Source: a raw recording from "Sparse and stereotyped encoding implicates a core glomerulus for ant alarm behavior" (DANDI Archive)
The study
The authors image odour-evoked calcium signals in the antennal lobe, the brain's first smell centre, of living clonal raider ants (Ooceraea biroi). They ask how alarm pheromones are represented across its glomeruli and how alike this is between individuals. Odours are alarm pheromones, general odorants, or paraffin oil as control.

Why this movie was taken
It is one recording of many, not chosen for what it shows. A worker 91-98 days into adulthood (ObirOrco-QF2, 15xQUAS-GCaMP6s) receives the alarm pheromone 4-methyl-3-heptanol (3%) from 2.3 to 7.3 s. GCaMP6s in olfactory sensory neuron axons brightens as calcium rises. Right antennal lobe; up is lateral, right is anterior, though the picture may be rotated or mirrored. Left panel: fluorescence, dim planes brightened, fixed contrast. Right panel: largest dF/F among the planes against the first two volumes, black 0% or less to white +150%; falls are not shown. Each frame is a maximum projection of 8 of 33 two-photon planes (35-140 µm deep, 15 µm apart), so depth is lost. 40 frames, about 1.2 s apart, 0 to 47.18 s; 0.385 µm per pixel. Sideways shifts were corrected per plane; bleaching and depth drift were not. Movement or drift can cause speckle, patches or bright edges at right.

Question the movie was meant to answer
Does fluorescence in the antennal lobe change around the odour pulse, and if so where, when and for how long?

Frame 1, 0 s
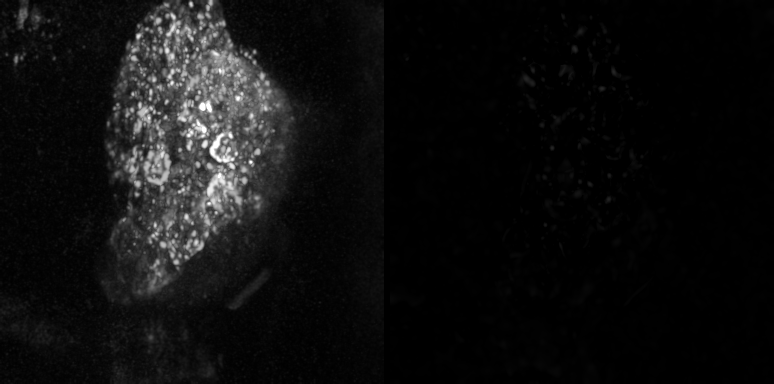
The antennal lobe is at rest, about two seconds before the odour arrives. Olfactory sensory neurons in the antenna send their axons here. In insects generally, each neuron uses one main odorant receptor together with the co-receptor Orco, and axons sharing a receptor converge on one glomerulus, where they excite projection neurons and are shaped by local inhibition. Clonal raider ants have roughly 500 glomeruli, reflecting a greatly expanded receptor family. When an odour opens receptor-Orco channels, spikes invade the axon terminals and calcium enters; GCaMP6s, expressed in Orco neurons, reports that presynaptic input rather than the lobe's output.

The pulse of 4-methyl-3-heptanol, an alarm pheromone, will test whether this message enters through a few dedicated glomeruli or many.

The axons already fluoresce without odour, filling the lobe with a dim haze, dense bright puncta and a few ring-like profiles. The puncta are probably terminal swellings or clumped indicator, and the rings perhaps axons around glomerular rims, so resting brightness is not itself activity. The dF/F map is nearly empty, as expected because this volume helps define the baseline; its faint specks look like noise or slight movement, and no glomerulus-sized region stands out.

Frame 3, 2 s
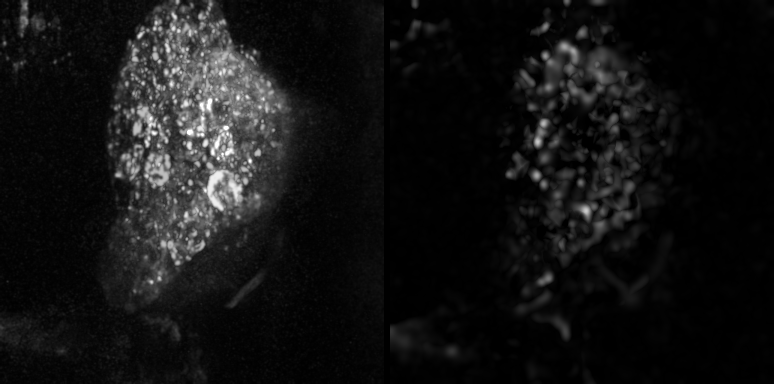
The brain shifts in depth just as the odour is due to arrive, so this volume does not yet show a clear calcium response. Between 1 and 2 s, one ring of axons loses its bright crescent while its neighbour becomes a fuller ring, and a dim, rounded compartment at the tapered end of the lobe loses its outline without losing overall brightness. Calcium can brighten terminals but cannot redraw their outlines this quickly; the same planes are probably now cutting the glomeruli at another level. This supports the idea that axons form shells around glomerular rims.

The dF/F map fills with scattered spots and curved edges, including a branched structure outside the lobe, as displacement would produce. A few broader patches could hide early receptor-driven input, but cannot be separated from it. The ant may have moved, or pumping of haemolymph or gut may have pushed the brain; whether the pheromone triggered this is unknown. Any true response must appear as glomerulus-sized brightening that outlasts the shift.

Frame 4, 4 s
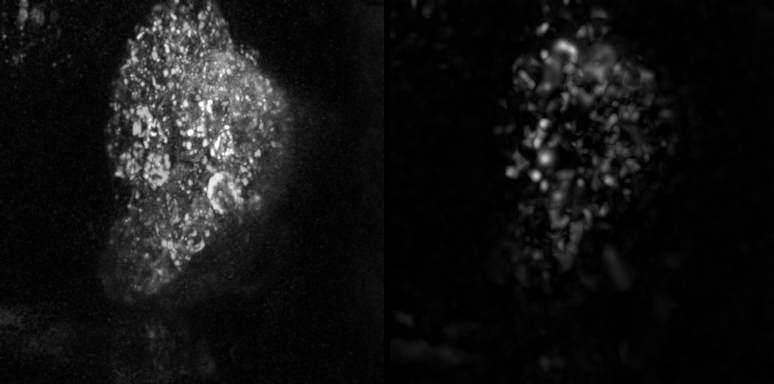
The brain stays displaced about a second into the pulse, so the brightening across the sensory axons cannot yet be read as odour input. The large ring opens into a crescent, but its neighbour does not regain the crescent it had at rest and the compartment at the tapered end does not recover its outline. The slender streak outside the lobe, plain in the axon fluorescence from 0 to 2 s, vanishes together with the branched dF/F trace, so the tissue has moved on rather than settled back.

One compact, round spot, faint at 2 s, more than doubles to about 80% dF/F. It is only about 4 to 5 µm across at half height, against some 13 to 15 µm for the large ring, so it could be part of a glomerulus or a cluster of terminals. It is a candidate for calcium entering pheromone-sensitive neurons.

However, the arc at one end of the lobe and several small spots brighten or stay bright with it, as a depth offset would produce. Most of the lobe shows only speckle, with no widespread recruitment. The round spot needs to persist and then decay after the odour ends.

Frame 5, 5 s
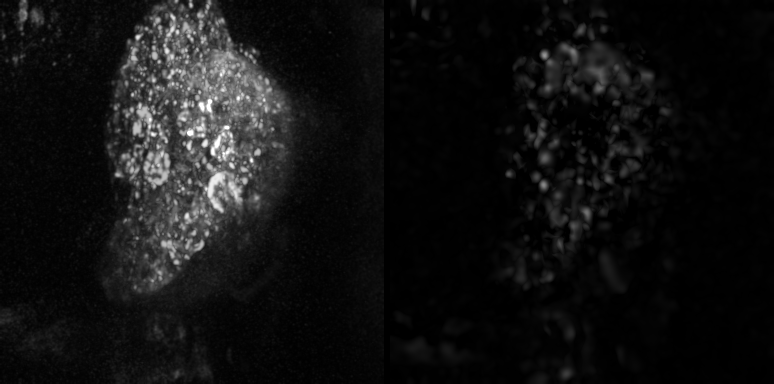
The brain swings part of the way back towards its resting depth while the pheromone is still flowing, and most of the bright signals in the lobe fall with it. The compact round spot loses about half its signal, the arc more than half, and several neighbouring spots about two-thirds, as the whole axon pattern comes to resemble the first volumes more closely. Receptor adaptation or GABA-mediated inhibition of the axon terminals, known in other insects, could cut calcium this early, but a shared fall in so many separate places is better explained by position. That weakens my earlier reading of the round spot as a candidate response.

The broad, soft patch beside the arc falls less, by about a third, while the V-shaped patch next to it loses most of its signal. The broad patch could be weak, sustained input to one or more glomeruli, yet it first appeared during the shift, so a depth offset remains possible. The rest of the lobe shows no widespread recruitment.

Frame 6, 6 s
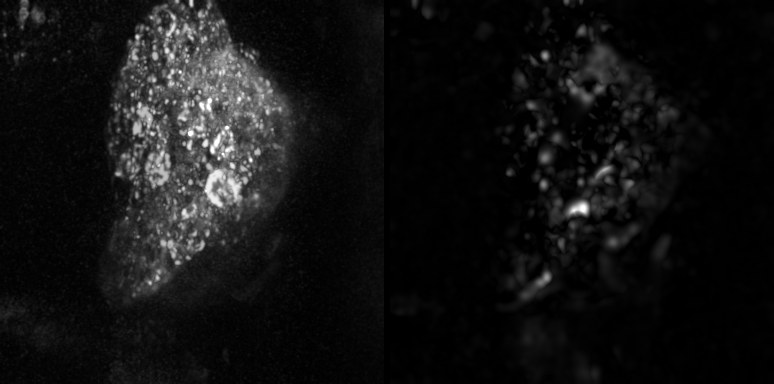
The brain appears to move in depth again with about a second of odour left, so the strongest signal in the lobe is probably not pheromone input. A crescent beside the large ring of axons flares to the brightest dF/F so far, but it coincides with a small ring-like profile coming into view there. A thinner arc lies where the large ring's outline closes again, and a streak follows the edge of the lobe's tapered end as the compartment there dims. This resembles the arrangement at 2 s, suggesting recurrent displacement, perhaps from muscle contraction or haemolymph pumping.

Between the crescent and the large ring, a soft signal rises from about 10% to 25% dF/F. It could be the start of calcium entry into one glomerulus, but it is still too faint and too close to moving edges to judge.

The broad, soft patch at the opposite end persists while the arc beside it largely disappears, and several compact spots hold, but no widespread recruitment appears. Whether any of these signals decays after odour offset will be the useful test.

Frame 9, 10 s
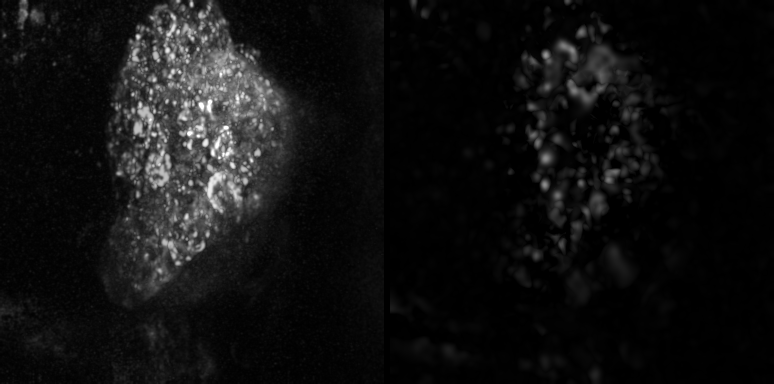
The lobe now has its best candidate for pheromone-driven calcium: a soft oval patch between the crescent and the large ring of axons. It reaches about 40% dF/F at 7 to 8 s, as the 5 s pulse ends at about 7.3 s, and is still above 30% at 10 s. At about 7 by 9 µm it could be one small glomerulus or part of one. It keeps its place and most of its strength while the large ring changes from nearly closed at 8 s to an open crescent at 10 s, which a moving edge should not do. Its peak late in the pulse would fit slow odour delivery and the slow build-up of GCaMP6s, though a depth effect is not excluded.

The other large changes still follow brain position. The bright crescent weakens by 7 s, lingers at 8 s and fades strongly by 10 s as the ring opens, and the arc near the broad patch returns in the same state, so both probably mark axon shells moving through the imaged planes. The broad patch dims at 7 to 8 s and recovers after the odour, so my reading of its persistence as receptor input now looks too generous. No widespread recruitment of sensory terminals is evident; a smooth decay of the oval patch would favour calcium.

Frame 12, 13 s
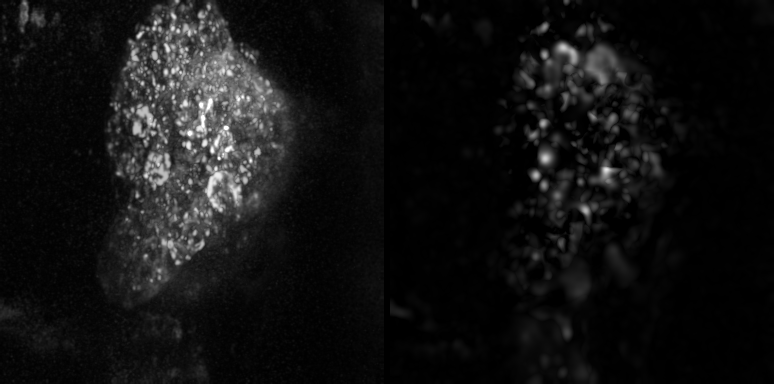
The oval patch beside the large ring of axons now behaves as a fading odour response should. It falls from about a third above baseline at 10 s to roughly a quarter at 11 s and to 10 to 15% by 12 to 13 s, four to six seconds after the pheromone stopped. That pace suits calcium leaving terminals and GCaMP6s releasing it, so weak input to one glomerulus is plausible.

Nothing else settles towards rest in this way. The broad, soft patch and the arc beside it brighten at 11 s, dim at 12 s and brighten again at 13 s, a shared alternation that fits repeated brain displacement better than separate calcium events in their axons.

The V-shaped patch strengthens at 11 s, then loses more than half its signal by 13 s; this could be calcium clearing, but it comes as the broad patch brightens, which suggests a changed depth. The soft round spot across the lobe is stronger at 13 s than at 10 s, which simple GCaMP6s decay would not produce. A mid-lobe flare with an unnaturally straight edge is probably from motion. Widespread recruitment of sensory terminals remains absent.

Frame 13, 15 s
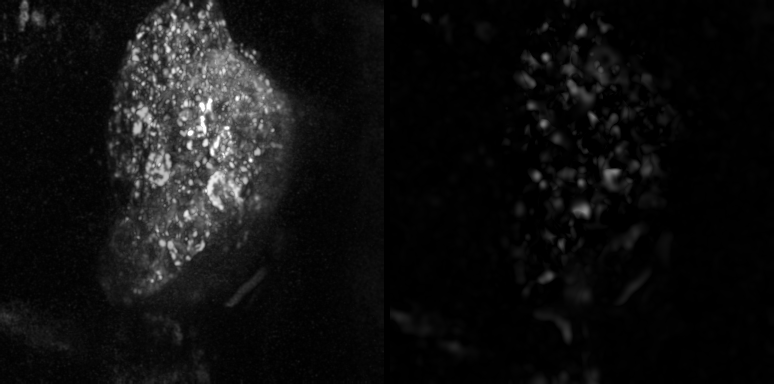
The brain shifts part of the way back towards its starting depth about eight seconds after the pheromone ended, and the round spot fails as a candidate odour response. The spot, strong at 13 s, nearly vanishes in one volume. GCaMP6s usually needs longer than that to clear a strong calcium signal, so the late sensory-neuron firing I considered is now unlikely. The arc also disappears and the broad patch shrinks to a faint ring.

Outside the lobe, the slender streak, about 20 µm long and perhaps a nerve bundle or trachea, is sharp again in the axon fluorescence, as it was from 0 to 2 s, and a curved dF/F trace lies beyond the tapered end. With the axon pattern also closer to that of the first volumes, signals that exist only because the tissue has left its starting depth would all dim together, as they do. The return is partial, since the ring that lost its crescent at 2 s does not regain it.

The oval patch beside the large ring has by now faded to under 10%, continuing its smoother decline. The straight-edged flare and several compact spots persist without growing into a glomerulus-wide response.

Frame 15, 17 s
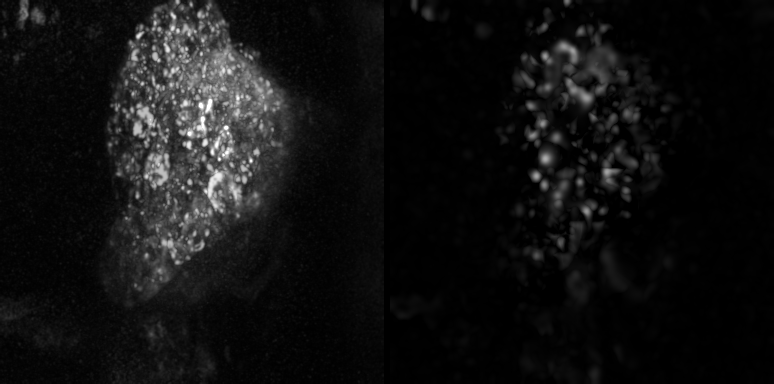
The brain appears to be moving away from its starting depth again about ten seconds after the odour ended, and the displaced signals return with it. By 16 s the slender streak outside the lobe has disappeared, while the soft round spot, the arc and the broad patch have all reappeared; the spot and arc are stronger still at 17 s. Sensory neurons serving separate glomeruli could fire together late, but a shared reappearance just as the streak leaves the imaged planes is better explained by displacement.

The V-shaped patch fades at 16 s, then brightens at 17 s alongside the broad patch, so these two do not simply exchange with depth. Their axon territories may lie in different planes that shift unequally as the tissue tilts or stretches. The straight-edged flare peaks at 16 s and weakens.

The oval patch beside the large ring does not come back with the others and stays below 10%, which sets it apart from the signals that follow position. Sensory terminals still show no lobe-wide recruitment.

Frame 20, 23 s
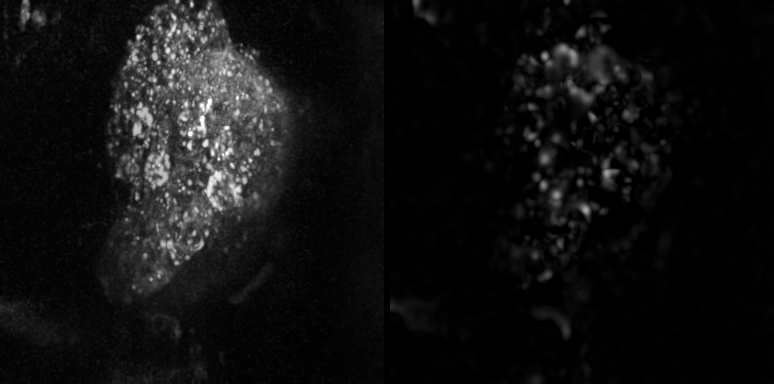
The brain keeps shifting through several depths 11 to 16 s after the pheromone ended, which gives a useful test of the earlier odour candidate. At 18 s the axons around the large ring return almost exactly to their arrangement of 7 to 8 s, crescent included, yet the oval patch between them stays dark, at about 7% against 40% before. Position alone should have restored it, so calcium that rose with the odour and has since cleared is the likelier reading, though slow drift or bleaching could contribute.

The soft round spot behaves differently. It is strong at 17 s, dim from 18 to 21 s, brightest at 22 s and dim again at 23 s, peaking when the slender streak outside the lobe is absent and weakening when the streak appears. GCaMP6s would probably not clear such strong signals within one volume, so this is more likely one axon territory entering and leaving the imaged planes.

The arc vanishes at 18 s while the broad patch remains as a ring; at 19 s the arc is back and the patch is faint, so the two do not always alternate together. Planes are sampled in sequence, so a faster pump, perhaps haemolymph or pharyngeal, could catch each at a different phase.

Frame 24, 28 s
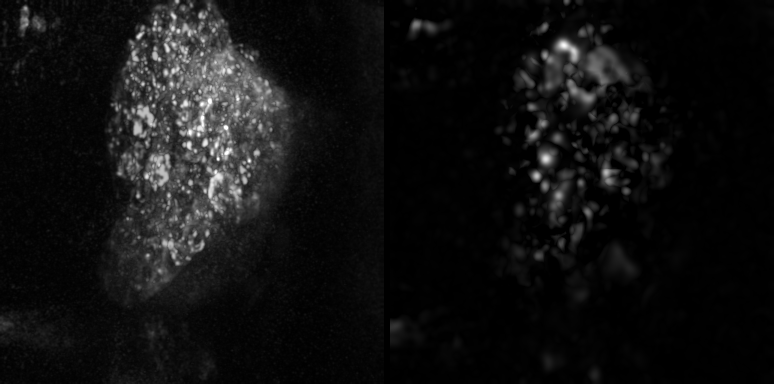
The sensory terminals show no renewed odour response 16 to 21 s after the pheromone stopped, and brain displacement continues to account best for the changing signals. The large ring of axons opens into a crescent at 24 s, closes at 25 to 27 s and opens again at 28 s; the dF/F crescent beside it is strong at 23 and 25 s and weak when the ring is open. The broad patch nearly vanishes at 24 s and returns one volume later, a swing that argues against slow calcium clearance.

The open ring coincides with the slender streak outside the lobe at 24 s but not at 28 s, which supports planes being caught at different phases of a faster, unidentified pump. The soft round spot climbs from 24 to 28 s, and the arc flares at 28 s; spontaneous firing is possible, but their earlier shared swings favour depth. The V-shaped patch is moderate at 24 to 25 s and then strengthens by more than half at 27 to 28 s, too late to be tied to odour offset.

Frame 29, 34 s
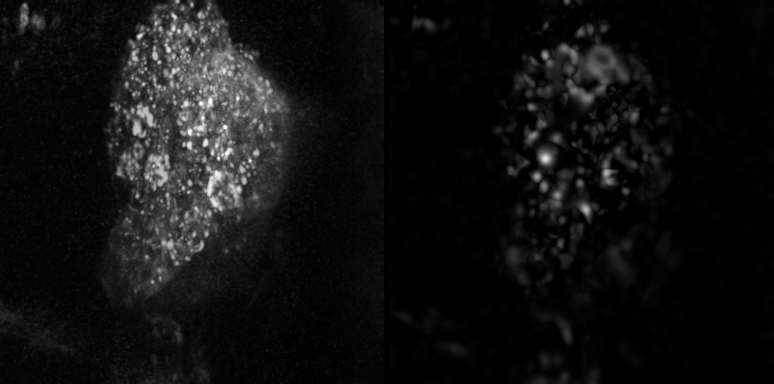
The sensory axons show no late calcium signal that could be tied to the odour 22 to 27 s after the pheromone stopped, and the lobe keeps cycling through positions it has already visited. At 30 s the soft round spot dims sharply and the broad patch nearly halves, just as the slender streak outside the lobe reappears; by 31 s both territories have largely returned. That repeats the earlier link between the spot's dimming and the streak entering view. The curved trace beyond the tapered end is less informative, since it is already present at 29 s while the spot is bright.

The crescent beside the large axon ring is strong at 30 and 33 s, when the ring is more closed, and weak at 31 s, when it is open, while the arc fades at 29 s and is back at full strength by 31 s. The V-shaped patch peaks at 29 s, weakens by 31 s and recovers at 33 s, so sustained calcium there is unlikely.

The spot's strength between dips probably reflects a lasting depth offset from the baseline volumes; ongoing spontaneous firing is possible but untested here.

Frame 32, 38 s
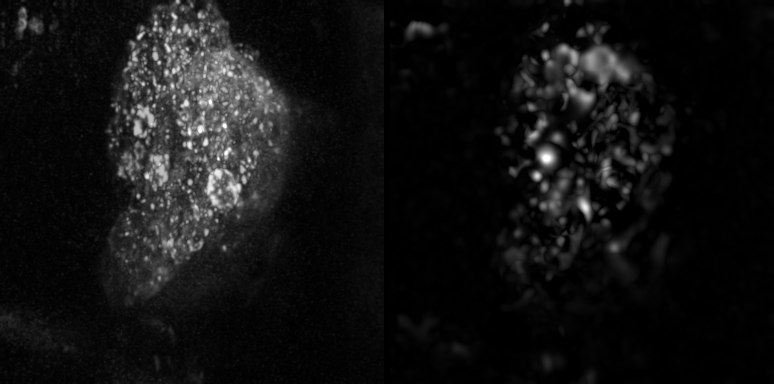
The sensory axons show no calcium signal tied to the odour 28 to 30 s after the pheromone ended, and brain displacement remains the better explanation for what changes. The soft round spot loses nearly half its signal at 35 s, as the slender streak outside the lobe appears, then recovers by 36 s and is stronger still at 38 s. Such a fast, reversible drop is hard to attribute to GCaMP6s clearing.

The crescent stays weak at 35 and 36 s and flares at 38 s as the large axon ring closes, while the arc does nearly the opposite. That opposition fits two axon shells lying on different sides of the imaged planes; the spot, strong at both 36 and 38 s, follows neither, perhaps because separately sampled planes are caught at different phases of a faster pump.

The V-shaped patch holds fairly steady while the broad patch strengthens by 38 s. Slow depth drift is probable there, though late spontaneous firing cannot be excluded.

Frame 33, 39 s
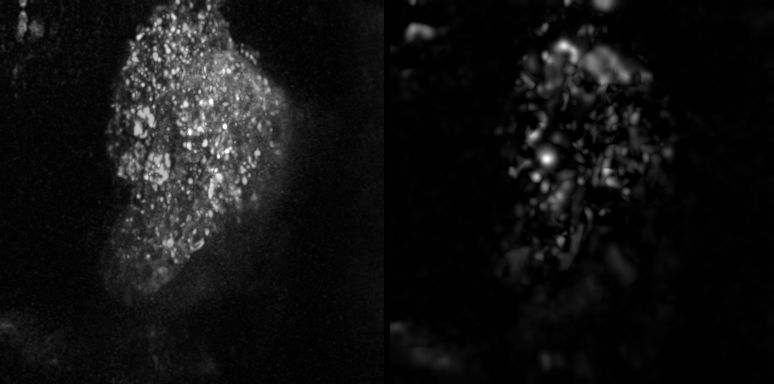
The lobe slips back into its other recurring position about 31 s after the pheromone ended, and the sensory axons show no renewed calcium signal that could follow the pulse. Within one volume the large axon ring opens into a crescent, the bright dF/F crescent beside it disappears, and the arc at the opposite end strengthens. This is the same opposition seen before, and so complete a loss is probably too fast for GCaMP6s clearance alone.

The V-shaped patch also loses most of its signal, so it is not simply drifting slowly. The broad patch beside it dims by about a fifth and changes outline, while the soft round spot stays nearly as bright. Their axon territories probably lie in planes caught at a different phase of the movement. Faint signal also appears in tissue beyond the lobe, which favours displacement. Continued firing in the spot's neurons remains possible, but lobe-wide recruitment is absent.

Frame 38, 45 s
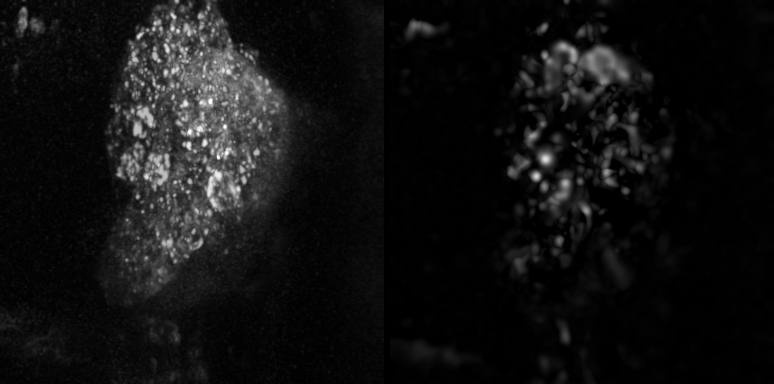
The sensory axons show no renewed odour response 32 to 37 s after the pulse ended, but one new signal appears and stays. A compact patch about 5 to 6 µm across, between the round spot and the crescent, doubles from roughly 40% to 85% dF/F at 41 s, with a matching rise in axon fluorescence, and remains above 60% through 45 s. It starts some 34 s after the odour and holds while other signals swing, so it could be spontaneous firing in one group of neurons, or a lasting change of depth.

The large axon ring closes gradually from 39 s, is fullest at 44 s and opens slightly by 45 s. The crescent beside it climbs in step to about 75% at 44 s, then falls. The arc is strong at 41 s while the ring is already filling, so the opposition I described at 39 s is looser than I said.

The soft round spot dips at 40 s, peaks at 44 s and dims at 45 s, and the V-shaped patch returns by 40 s and weakens again at 45 s. The broad patch rounds into a glomerulus-like profile with a dimmer centre; persistence this late more probably reflects a depth offset that exposes an axon shell. No lobe-wide recruitment appears.

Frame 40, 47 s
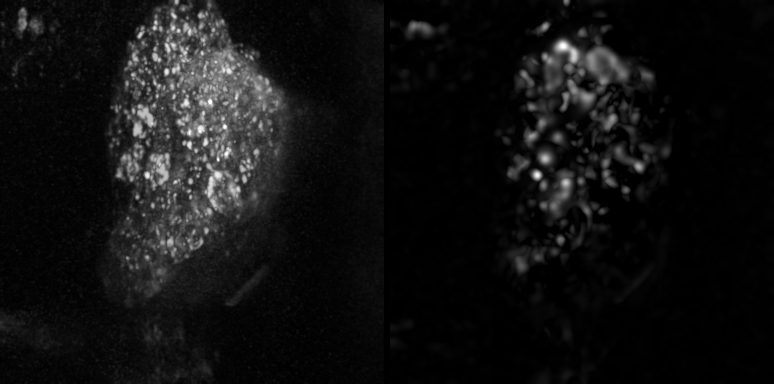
The recording ends 40 s after the pheromone stopped, with the brain apparently still moving in depth and no late return of odour-driven calcium in the sensory axons. The slender streak outside the lobe returns at 46 s and sharpens by 47 s, while the arc flares in the last volume. The V-shaped patch strengthens at 46 s and then holds, and the broad patch keeps its glomerulus-like rim and dimmer centre.

The soft round spot dims only modestly although the streak is clearly in view, so the link between streak and spot is looser than I claimed. Separately sampled planes caught at different phases of movement, or slow drift, could explain this; continued spontaneous firing in the spot's neurons cannot be excluded.

This movie therefore leaves one weak candidate for a pheromone response, the oval patch beside the large axon ring that rose late in the pulse and had faded by about 15 s, with no lobe-wide recruitment. So little activity would suit other recordings in this species, in which alarm pheromones engaged only a few glomeruli (PMC11265976). Weak, brief input, or input in the unshown planes, could still be missed.

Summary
Each olfactory sensory neuron typically sends its axon to one glomerulus. Odour opens receptor-Orco channels, spikes reach the terminals, and GCaMP6s reports the calcium that enters. In this movie the axons were fluorescent at rest (0 to 1 s). At about 2 s, close to odour onset, the brain shifted in depth, more than between any other two volumes, and the lobe never fully regained its first arrangement: one ring lost its bright crescent for good. Smaller swings continued to 47 s.

Against this, one soft oval patch of about 7 by 9 µm, between the crescent and the large axon ring, rose from 6 s, reached about 40% at 7 to 8 s and faded by about 15 s. The crescent, arc, round spot and broad patch instead faded and returned, often within one volume.

The slender streak outside the lobe was present from 0 to 2 s, and its returns often coincide with a dim spot, as a partial return towards the starting depth would produce. The later strength of the spot and patch suggests lasting drift as well.

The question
The movie answers partly. Fluorescence changes in compact spots, an arc and broader patches from about 2 s to the end, but most of these changes follow brain position. The best odour candidate is the oval patch. It survived a change in the large ring between 8 and 10 s, declined smoothly after the pulse, and stayed dark at 18 s (about 7%) when its surroundings looked almost as they had at 7 to 8 s. My confidence that it is calcium is moderate: signals with a similar time course can be found at other moments, slow drift or bleaching (the picture dims by about a tenth) could hide a return, and I found no clear match in a second recording of this odour from the same ant. The round spot is bright at 17 and 34 s, long after offset, when a phasic response should have decayed. There is no lobe-wide recruitment, which fits sparse alarm-pheromone responses in this species (PMC11265976). Weak or brief input, falls in calcium, and responses in the 25 planes not shown could be missed.

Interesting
1. Some sensory axons form rings with dim centres (0 and 6 s), the large one about 13 to 15 µm across. They may terminate mainly around glomerular rims, leaving cores to other neurites. I am moderately confident, since a projection can distort outlines. Fine-step stacks with synaptic and projection-neuron labels would test this.

2. The largest displacement falls at odour onset. A step at the same moment stands out in most of the other recordings I compared, from this and other ants and with another alarm pheromone. It could be an alarm-related motor response, a push from the odour airstream, or a start-up effect; the later swings could be gut, pharyngeal or haemolymph pumping. I am fairly confident of the movement but not of its cause. Faster imaging with a calcium-insensitive marker, alongside body video, across pheromone and paraffin-oil trials would separate these.

3. Several signals strengthen late: the round spot, the broad patch with its glomerulus-like rim (34 and 47 s), and a compact patch that doubles at 41 s and stays. Drift is the likelier cause, but spontaneous firing of their sensory neurons is possible; my confidence in activity is low. Long no-odour recordings with ratiometric correction, followed by silencing the antennal nerve, would test it.

